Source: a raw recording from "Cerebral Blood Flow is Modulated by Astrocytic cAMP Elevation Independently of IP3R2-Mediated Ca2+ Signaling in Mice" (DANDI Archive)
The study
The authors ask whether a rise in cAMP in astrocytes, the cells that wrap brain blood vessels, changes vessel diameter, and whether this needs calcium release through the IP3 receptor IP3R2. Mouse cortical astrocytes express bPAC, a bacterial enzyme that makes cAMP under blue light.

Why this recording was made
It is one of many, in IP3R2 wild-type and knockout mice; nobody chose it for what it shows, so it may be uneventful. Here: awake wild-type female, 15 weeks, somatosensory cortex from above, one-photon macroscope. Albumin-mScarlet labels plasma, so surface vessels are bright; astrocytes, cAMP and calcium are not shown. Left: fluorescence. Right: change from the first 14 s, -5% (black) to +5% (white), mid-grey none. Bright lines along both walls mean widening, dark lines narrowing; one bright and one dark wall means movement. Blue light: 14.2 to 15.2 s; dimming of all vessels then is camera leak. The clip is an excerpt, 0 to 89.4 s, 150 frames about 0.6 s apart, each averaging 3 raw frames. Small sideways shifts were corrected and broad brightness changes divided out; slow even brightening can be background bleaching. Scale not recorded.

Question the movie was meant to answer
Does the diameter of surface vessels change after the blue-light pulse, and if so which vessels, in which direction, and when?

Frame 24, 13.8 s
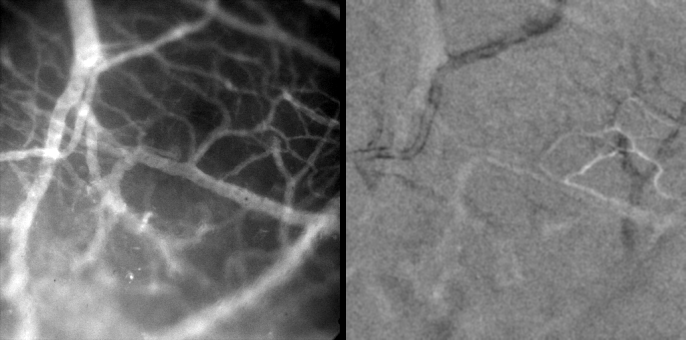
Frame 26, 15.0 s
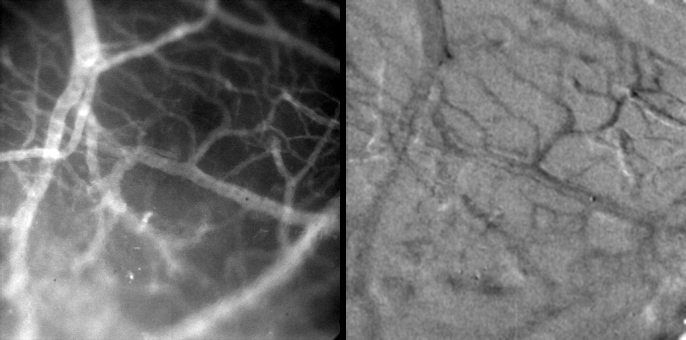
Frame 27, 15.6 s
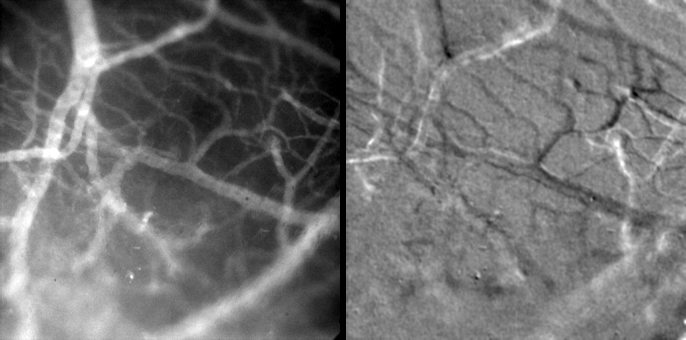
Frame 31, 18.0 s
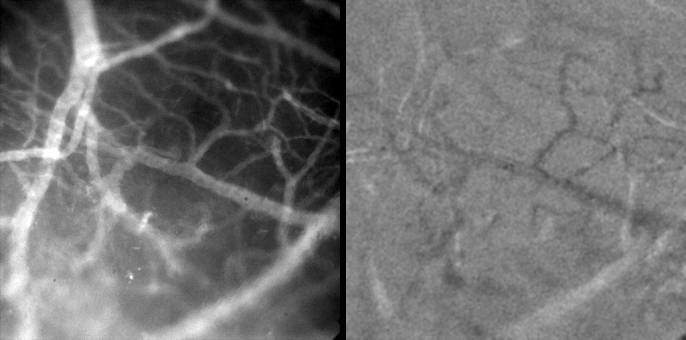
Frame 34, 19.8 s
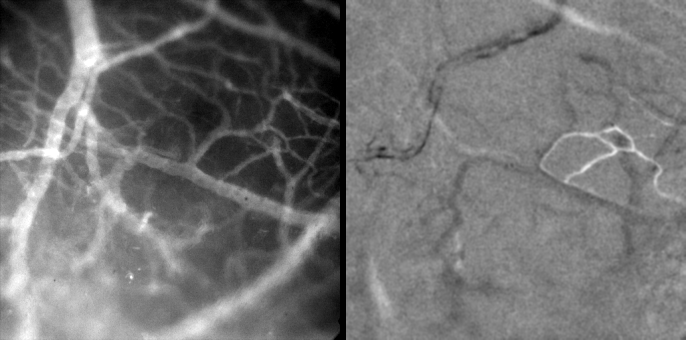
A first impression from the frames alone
Plasma-rich bolus enters a small venular loop and leaves by several outlets, with different outlets lit at different times. Seen: at 9.6 s the curved tributary and its streak in the vein are bright. At 13.8 s mainly the inner and wavy branches light, with the curved tributary faint. At 19.8-20.4 s all three outlets light together, far more strongly, and the curved tributary's streak passes the crossing. The notes describe plasma-rich flow but not this changing choice of outlet. Inference: one junction sends red-cell-poor blood along different routes, perhaps because a leukocyte briefly blocks red cells upstream while plasma passes, or because small pressure changes alter red-cell partitioning. Known: red cells and plasma divide unequally at microvascular bifurcations. Two strong events (13.8 and 19.8 s) fall while the artery is narrow, but 9.6 s falls while it is wide, so arterial phase alone does not explain them. Flow direction is not proven.

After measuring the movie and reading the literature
Cell-poor blood pulses through a small venule loop
For one to two seconds, blood that seems to carry few red cells fills a tiny vessel loop on the mouse brain surface; smaller pulses follow, and one of them clearly favours a different branch.

Small venules on the brain surface collect blood from many capillaries. Only plasma is labelled here, so a vessel brightens by widening or by carrying fewer red cells. Red cells were not imaged, and flow direction cannot be settled at 0.6 s per frame; everything about cause is therefore untested.

What is seen is one strong event. At 19.2-21.6 s a mesh of fine vessels around the end of an arterial limb lights up and clears. The inner branch gains 2.9%, about 11 times noise. Of 76 small-vessel segments, only 4 brighten by over 1%, all in the mesh or the vein that carries its streak. The tissue moves at most 0.04 px. The wavy branch does not widen, and a streak follows along the vein's near side. I infer a slug of red-cell-poor blood. Some results fit less well: the loop limbs brighten more than loss of red cells predicts at an assumed haematocrit of 0.4, the contrast rise depends on method, and the vein's far side brightens too, by under half as much.

A weaker event at 13.8 s began before the blue light and left the lower loop limb dark. The 9.6 s event is within noise, and the curved tributary's faintness at 13.8 s is largely a matter of baseline.

Does the choice of outlet change? Eight events pass 3 SD, against two negative excursions. Three of 8 favour one side by over 2 noise SD; only 1 of 8, at 58.2 s, favours the upper limb and curved tributary. Inner and wavy rise together (r=0.70), inner and curved hardly do (0.12), but two separate supplies are not shown. The wavy branch leads the strong event and may be an inlet.

Five of 8 events fall while the artery is narrow, but the correlation vanishes without the two largest. No stalled leukocyte is visible. Similar brief on-axis brightenings occur in 3 of 5 other movies, including a knockout, judged by inspection; routing was not tested there.

Processing: averaging three raw frames cannot create a bright loop confined to a few vessels, but it can make outlets filled in sequence look simultaneous and blur timing. Dividing out broad brightness cannot make such narrow lines. The 14 s reference includes part of the first event, slightly reducing it. The excerpt limits the event count.

The source paper was not found. Fluctuating red-cell distribution at branches is established (PMC6750893). What remains is a clear awake example in venules, not a new principle.

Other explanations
1. Brief dilation of small venules, about 15%. For: vessels are near the resolution limit; loop-limb contrast ratios are higher than plasma alone predicts at haematocrit 0.4. Against: narrow change profile, no widening of the wavy branch, streak carried into the vein, 1-2 s course.

2. Movement or refocus, under 5% for 19.8-21 s, higher for frames 26-30. For: broad mixed changes at 15-17.4 s; lower-limb brightening at 16.2 s is probably this or spill from the arterial end. Against: shift at most 0.04 px in the event and 4 of 76 segments lit.

3. Artery narrowing triggers slugs, about 25% as a contributing cause. For: 5 of 8 events have artery at -0.7 or lower, including the two strongest; correlation -0.38, p=0.007 over all frames. Against: without the two big events, r=-0.14, p=0.26; two of 8 have a wide artery (61.8 s, 75.0 s).

4. Leukocyte plug upstream, about 10% as cause. Nothing in the pixels shows a stalled cell; untested.

5. Blue light or cAMP, about 5%. The first event starts before the light; the strong one follows it by 5 s, so a contribution from the startle or light to that one is not excluded.

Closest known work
Nearest opened: PMC6750893 (passages), simulation and two-photon data in mouse cortex. It states that red cells make flow fluctuate in time, with alternating red-cell distribution and anticorrelated daughter velocities at diverging bifurcations, and that transient knowledge is limited. Same: fluctuating cell/plasma distribution. Differs: capillaries, time-averaged analysis. Left as new: a single plasma-bright slug seen filling a venular mesh and streaming into a pial vein in an awake mouse.

PMC7571285 (passages opened): microchannels; some daughter branches cell-free, and skewed profiles reverse partition. Differs: in vitro.

PMC12340613 (passages opened): capillary stalls in awake mouse cortex with red-cell flux. Differs: stalls and oxygen.

PMC10487464 (passages opened): same label and imaging; arteriole diameter only.

PMC4552763, PMC5038815 (abstracts only): strong plasma separation at bifurcations, modelled or in devices.

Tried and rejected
- Movement: shift at most 0.08 px in frames 21-42, at most 0.04 px in the event.
- 9.6 s as a curved-only event: within noise.
- 82.8 s as a lower-route event: +0.34%, 1.2 noise SD, withdrawn.
- Two independent route pairs: not supported by the bootstrap for the upper pair.
- A fixed link to arterial phase: fails without the two big events.
- Purely one-sided streak: the far side also rises, less.
- Direction inside single limbs: lags 0-0.2 s, inconsistent between events.
- Width fits for inner and curved: baseline fits unstable.
- Automatic searches mix arteries and veins; z 8.7 for the main event was matched by an edge event in 431, so no rate is given.

